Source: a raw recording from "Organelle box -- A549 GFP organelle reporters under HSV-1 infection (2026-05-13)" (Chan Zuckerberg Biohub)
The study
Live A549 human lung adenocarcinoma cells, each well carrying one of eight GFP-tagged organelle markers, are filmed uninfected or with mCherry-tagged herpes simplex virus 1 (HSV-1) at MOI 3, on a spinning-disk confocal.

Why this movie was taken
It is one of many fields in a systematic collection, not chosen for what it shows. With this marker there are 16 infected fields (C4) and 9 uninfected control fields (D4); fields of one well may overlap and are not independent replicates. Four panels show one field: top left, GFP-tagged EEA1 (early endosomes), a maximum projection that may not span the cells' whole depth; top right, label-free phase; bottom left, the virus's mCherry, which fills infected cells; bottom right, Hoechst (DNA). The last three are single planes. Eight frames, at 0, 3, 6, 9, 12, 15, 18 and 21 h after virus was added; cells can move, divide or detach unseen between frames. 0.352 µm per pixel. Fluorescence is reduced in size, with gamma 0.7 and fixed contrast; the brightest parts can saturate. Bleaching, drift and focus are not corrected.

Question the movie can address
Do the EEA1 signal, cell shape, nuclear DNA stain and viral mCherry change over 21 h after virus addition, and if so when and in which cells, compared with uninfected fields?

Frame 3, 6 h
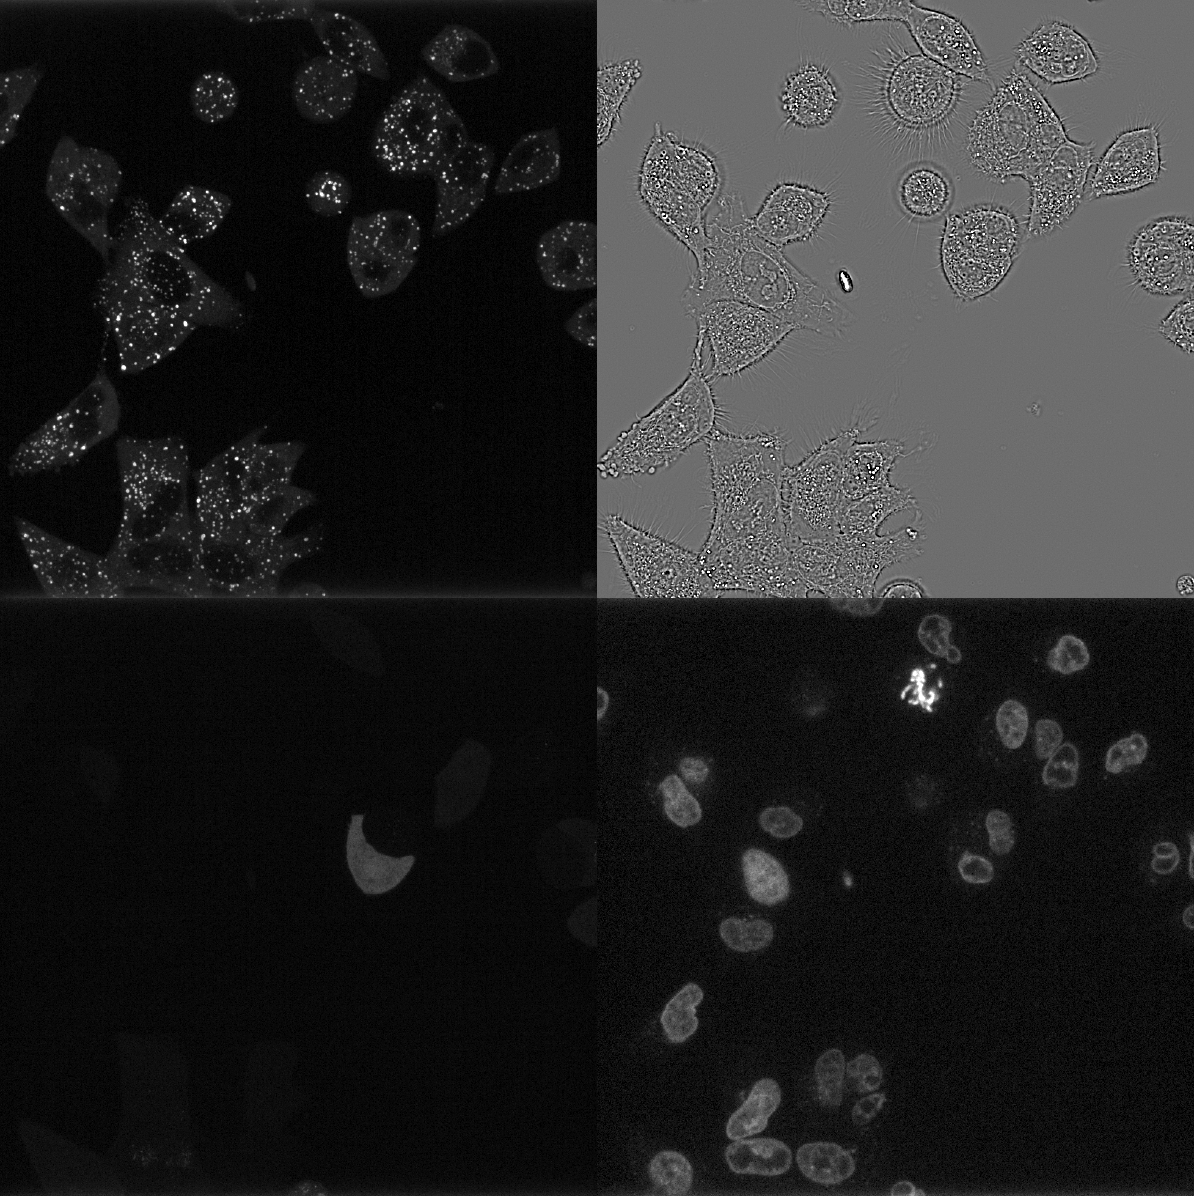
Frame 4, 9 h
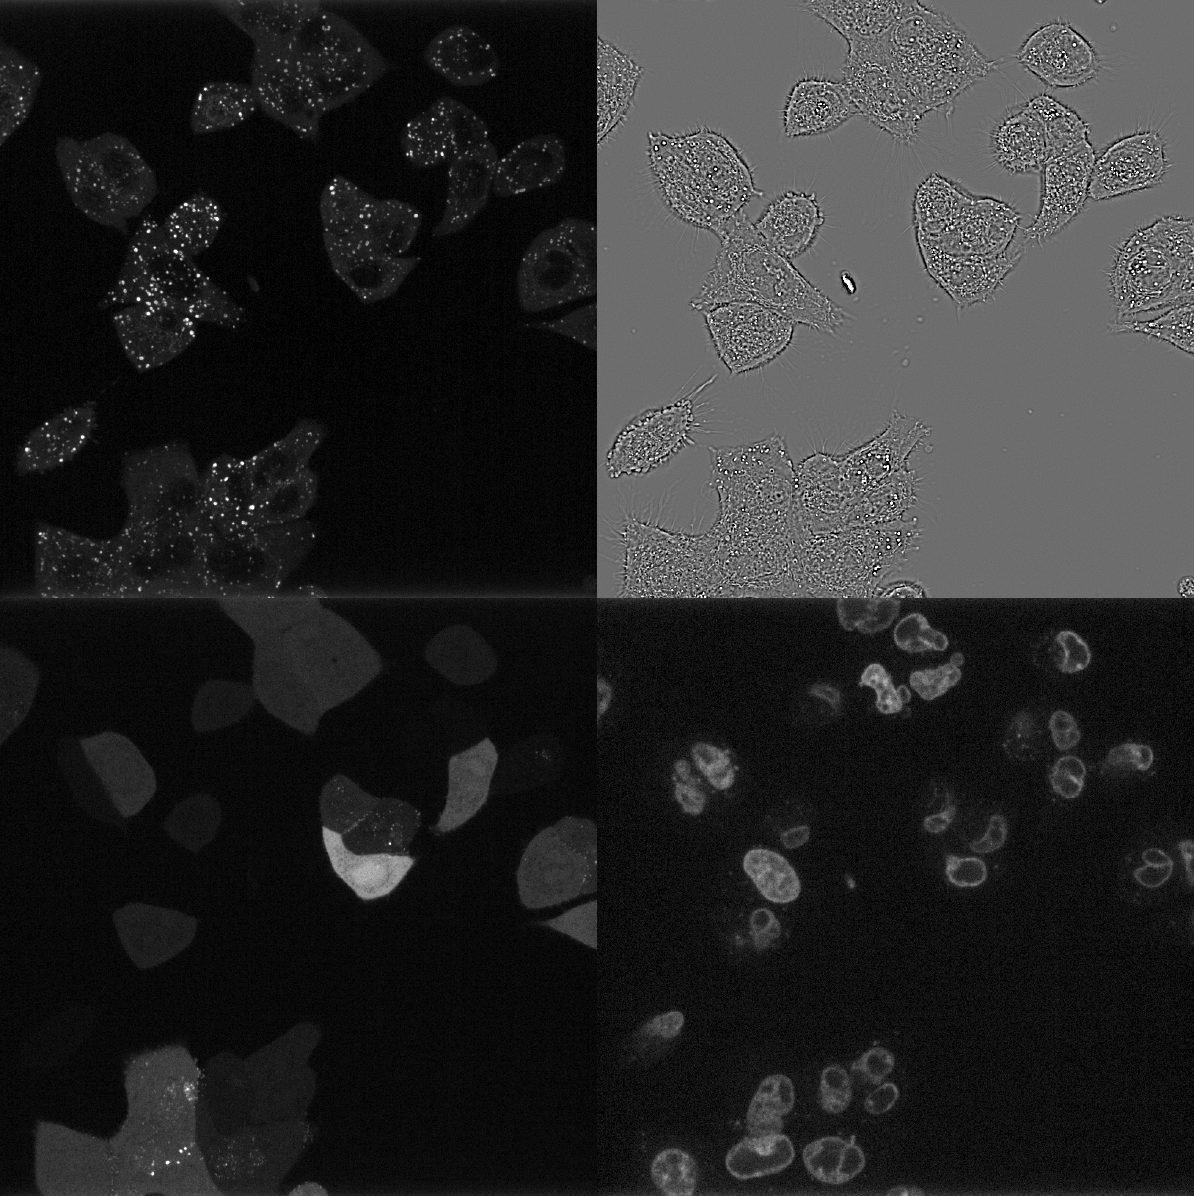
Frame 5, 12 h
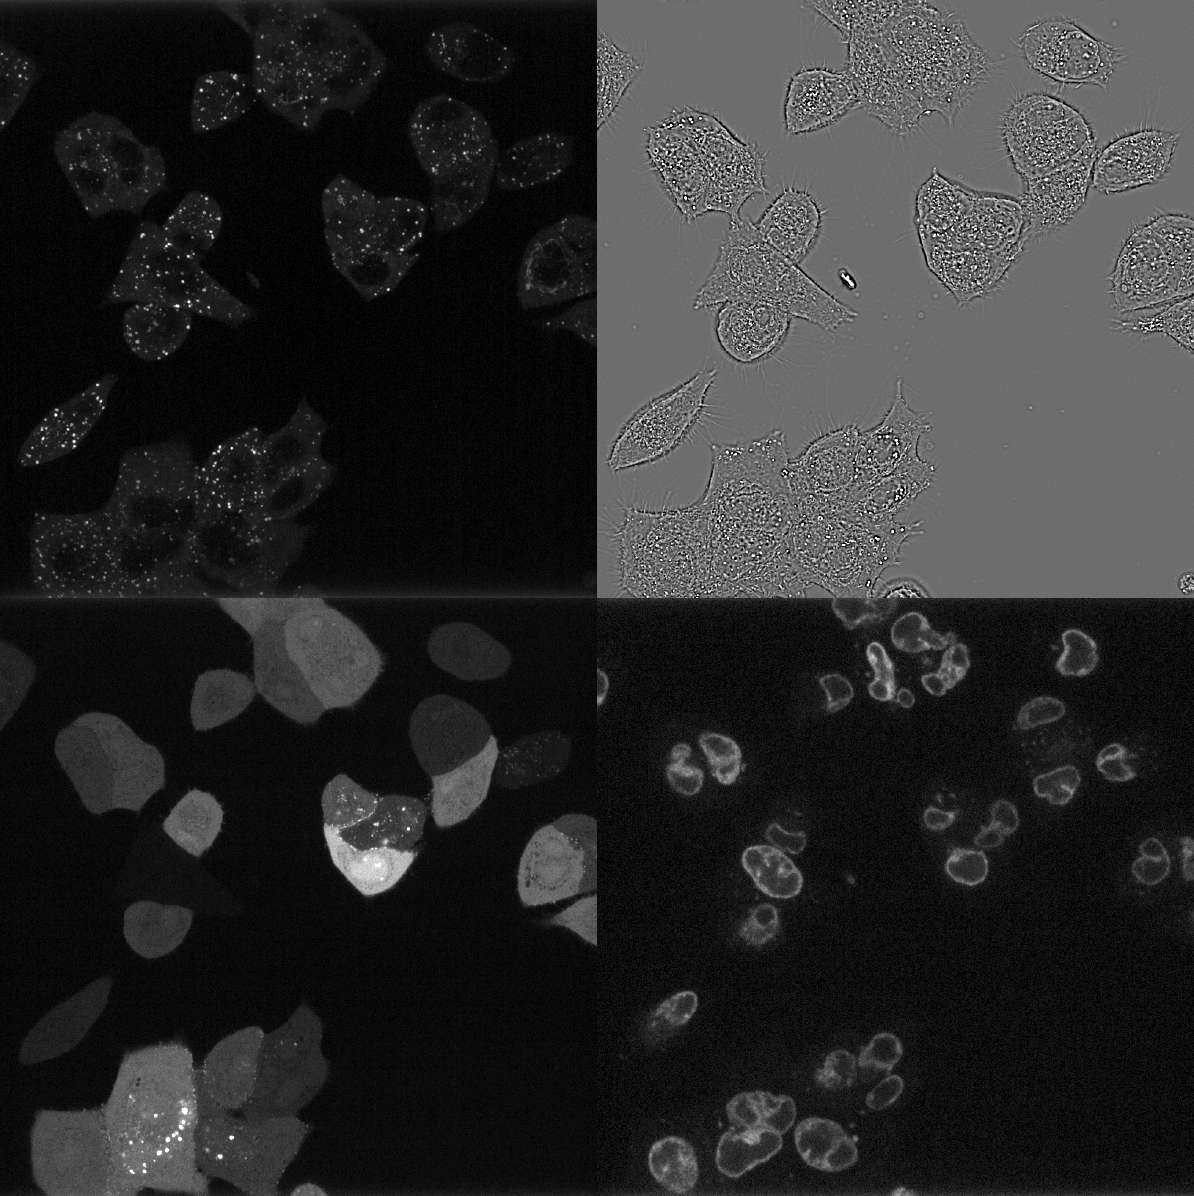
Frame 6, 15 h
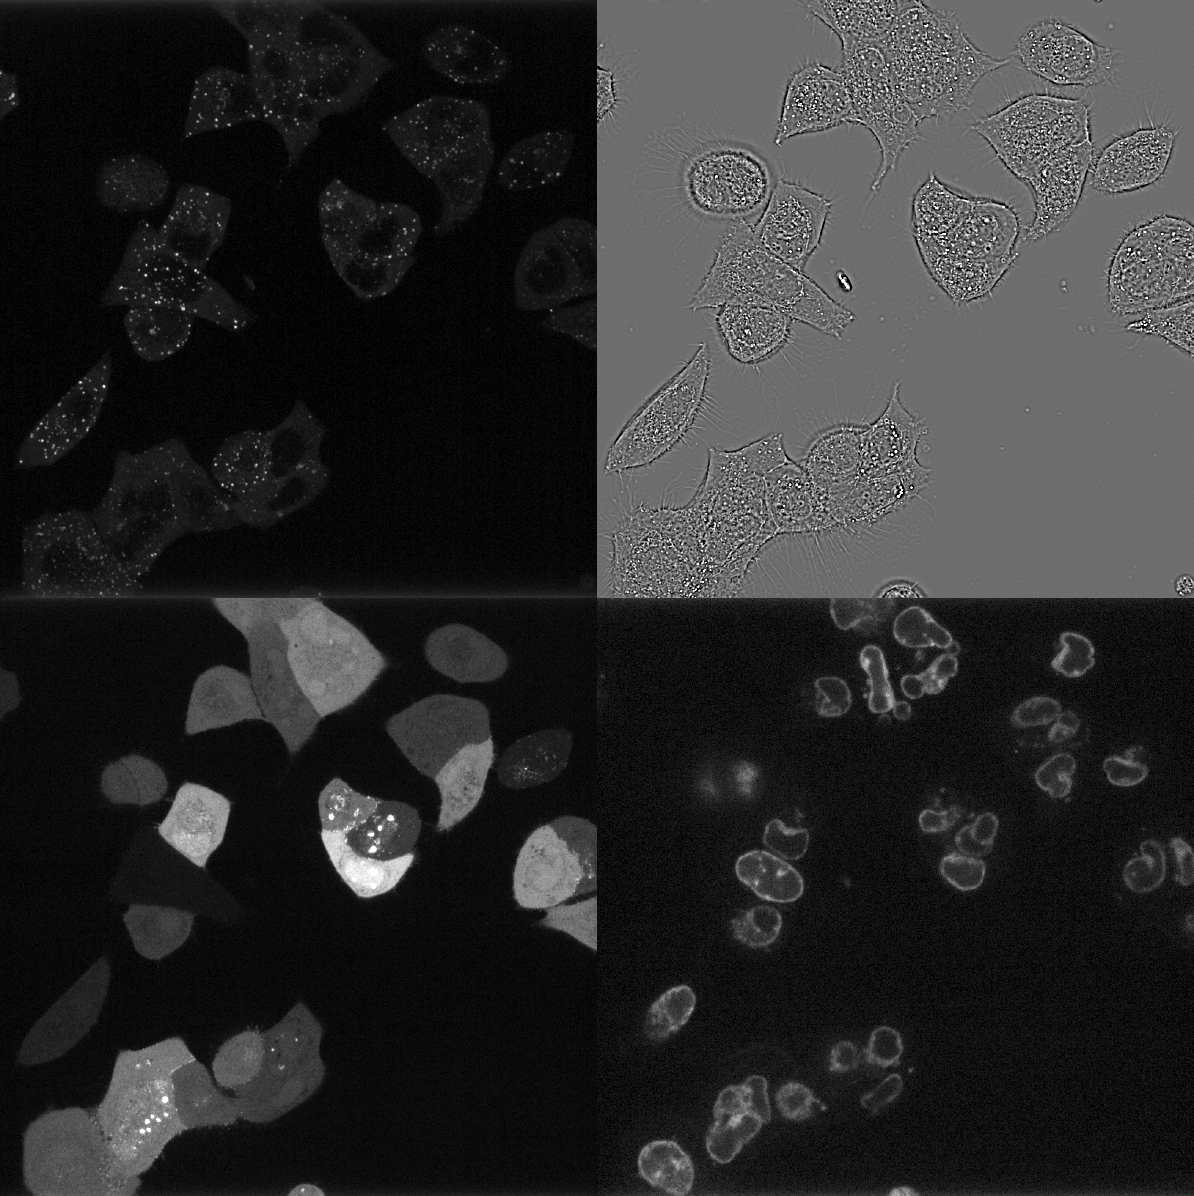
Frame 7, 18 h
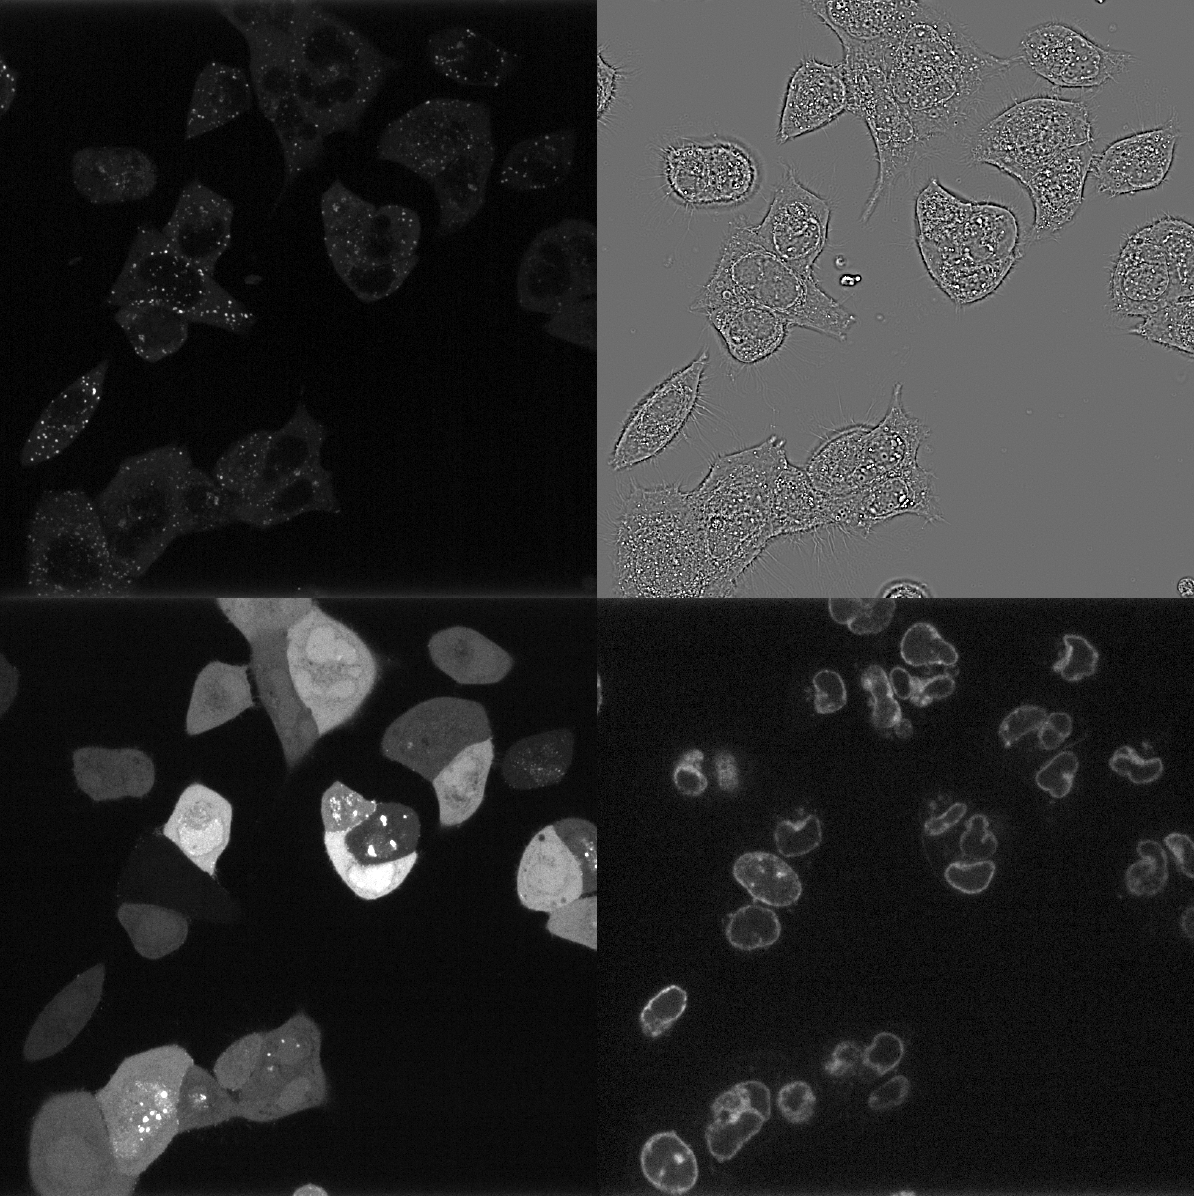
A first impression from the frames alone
Large mCherry bodies are clearest in cells with little diffuse mCherry. Frames: the crescent cell has the most diffuse mCherry, yet the largest discrete bodies lie in its two dimmer neighbours from 9 h. A third dim cell near the right-hand pair is speckled with puncta over weak diffuse signal from 9 h. Several bright cells, such as the large upper cell, look mostly smooth, but a fairly bright lower-island cell also holds bodies, so the relation is not strict. EEA1 was not enriched at the bodies at 12-21 h. Inference: dim cells may take up mCherry-rich material from bright neighbours, or a cell state may route the tagged protein into aggregates or assembly bodies instead of a diffuse pool. Bright diffuse signal could hide bodies in the brightest cells.

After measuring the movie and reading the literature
Early herpes mCherry bodies mostly sit inside nuclei
Some herpes-infected cells form bright mCherry bodies; 46 of the 47 largest seen at 6-9 h lay over the cell nucleus, and across four fields they were no commoner in dim cells, which fits known clumping or assembly of a tagged viral protein better than uptake from bright neighbours.

Some infected cells here carry discrete mCherry bodies while others fill smoothly. The first reader linked the bodies to dim cells and suggested uptake from bright neighbours. The bodies are real; the link fails, and uptake is a poor general cause.

First, what cannot be tested. The record does not name the protein that carries mCherry, and no viral or lysosomal marker is present, so the cause of the bodies is inference.

The local description holds. At 9 h the crescent cell is about eight times brighter than its two neighbours and unsaturated, and the neighbours hold the bodies. Bodies recur in 4 of 4 infected fields and in 0 of 2 uninfected fields at any time.

Across the four fields, nuclei with large bodies are not in dimmer cells. The correlation with diffuse mCherry is weakly positive at 9 and 12 h (rho 0.22) and near zero from 15 h; at 21 h bodies are spread over all brightness quartiles, 4/20, 7/19, 6/20 and 5/20. Bright signal did not hide moderate bodies at 15 h: at least 90% of inserted ones were recovered in every brightness class, although faint ones were lost.

Position is the informative feature. Of the large bodies, 46 of 47 at 6-9 h lie over a nucleus, against 0.55-0.59 for random nearby points, and this holds when nuclei rather than bodies are averaged. The claim is limited to large early bodies. Counting fainter puncta, 77 of 110 lie over nuclei at 9 h and 222 of 414 at 21 h. The reader's own dim pair is a counter-case: 4 of 10 puncta at 9 h and 6 of 11 large bodies at 12 h, though 11 of 12 at 15 h. Uptake or lysosomal mCherry could add to these cytoplasmic ones. Brighter surroundings were not commoner around body-bearing nuclei through 18 h and only slightly at 21 h.

Could processing have made this? mCherry and Hoechst are single planes, so no projection piled bodies over nuclei, but a single plane cannot rule out bodies just above or below. Saturation is absent in the crescent at 9 h. EEA1 is a projection, so its comparison with the bodies is weak.

The likeliest reading is a tagged viral protein, perhaps capsid protein VP26, gathering in the cell's own nucleus. The nearest paper opened, PMC3432071, describes nuclear aggregates of tagged VP26 in HSV-1. What remains unexplained is why some cells stay smooth: stage, a mixed or unstable stock, or cleavage of the fusion. Naming the construct and sequencing the stock would settle much of it. The finding is largely ordinary, with a caution that mCherry here does not simply fill infected cells.

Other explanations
1) Uptake from bright neighbours: about 0.05 as the general cause, about 0.15 as a contributor to cytoplasmic puncta such as those in the dim pair. Against: early large bodies are over nuclei; a brighter surround (>2x) was not commoner around nuclei with bodies: 1/5 vs 23/36 at 6 h, 5/12 vs 37/78 at 9 h, 6/22 vs 32/74 at 12 h, 9/24 vs 30/69 at 15 h, 9/22 vs 27/66 at 18 h. At 21 h it was slightly commoner, 10/22 vs 22/57. For: the dim pair does touch the brightest cell. Surround brightness is only a stand-in for contact.
2) Lysosomal or autophagic mCherry: about 0.1. Fits cytoplasmic puncta, not the early nuclear ones; no lysosome marker here.
3) Mixed or unstable virus stock, or cleavage of a fusion to free mCherry, explaining body-forming and smooth cells: about 0.3, compatible with the best explanation. For: a C4_11 cell with bodies but diffuse signal near 1-2 beside smooth bright cells. Against: many cells show both; genotype is untestable here.
4) Bodies above or below the nucleus: about 0.1. mCherry and Hoechst are single planes; z is unresolved.
5) Saturation, bleed-through or display: about 0.03. Present unsaturated at 9 h, absent from controls, not matching EEA1 in the main field.

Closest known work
PMC3432071 (opened, passages read), nearest: HSV-1 with tagged VP26 forms nuclear aggregates, depending on fluorophore, cell type and stage; some mRFP-VP26 strains aggregate late. Same: large fluorescent bodies in infected nuclei. Differs: the tag is known there and not here; here large bodies appear by 6 h and many cells stay smooth.
PMC5977239 (opened, passages read): HSV-2 VP26-mNeonGreen gives nuclear, punctate and membrane signal; says earlier HSV-1 VP26 fusions aggregate and some revert to non-fluorescent virus. Differs: no aggregates in that strain.
PMC4664988 (opened, passages read): review; VP26 is the usual capsid tag.
PMC7948757 (opened, passages read): eYFP-ICP0/gC-mCherry HSV-1 at MOI 3 varies in stage between cells; gC-mCherry is juxtanuclear then at the membrane, unlike the nuclear bodies here.
PMC3116869 (not opened, abstract opening only): PRV VP26-mRFP in nuclei beside a cell-filling reporter, by deliberate co-infection.
What is left as new: only the unexplained mix of body-forming and smooth cells in this stock.

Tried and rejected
Inverse relation to diffuse signal: not found at two thresholds. Masking: inserted bodies show only faint ones are lost at 15 h. Brighter surroundings: no excess through 18 h, slight at 21 h. EEA1 overlap: none in the main field, two exceptions elsewhere. Hoechst-poor position: not consistent. Nuclear position at all intensities: rejected; it holds for large early bodies, less for faint and late ones. The first detector counted texture in bright nuclei and is not used for counts. Limits: automatic segmentation, worst for lobed late nuclei; perinuclear rings can include a neighbour; no single-cell tracking; the other 12 C4 fields and the lysosome and Golgi wells were not available.

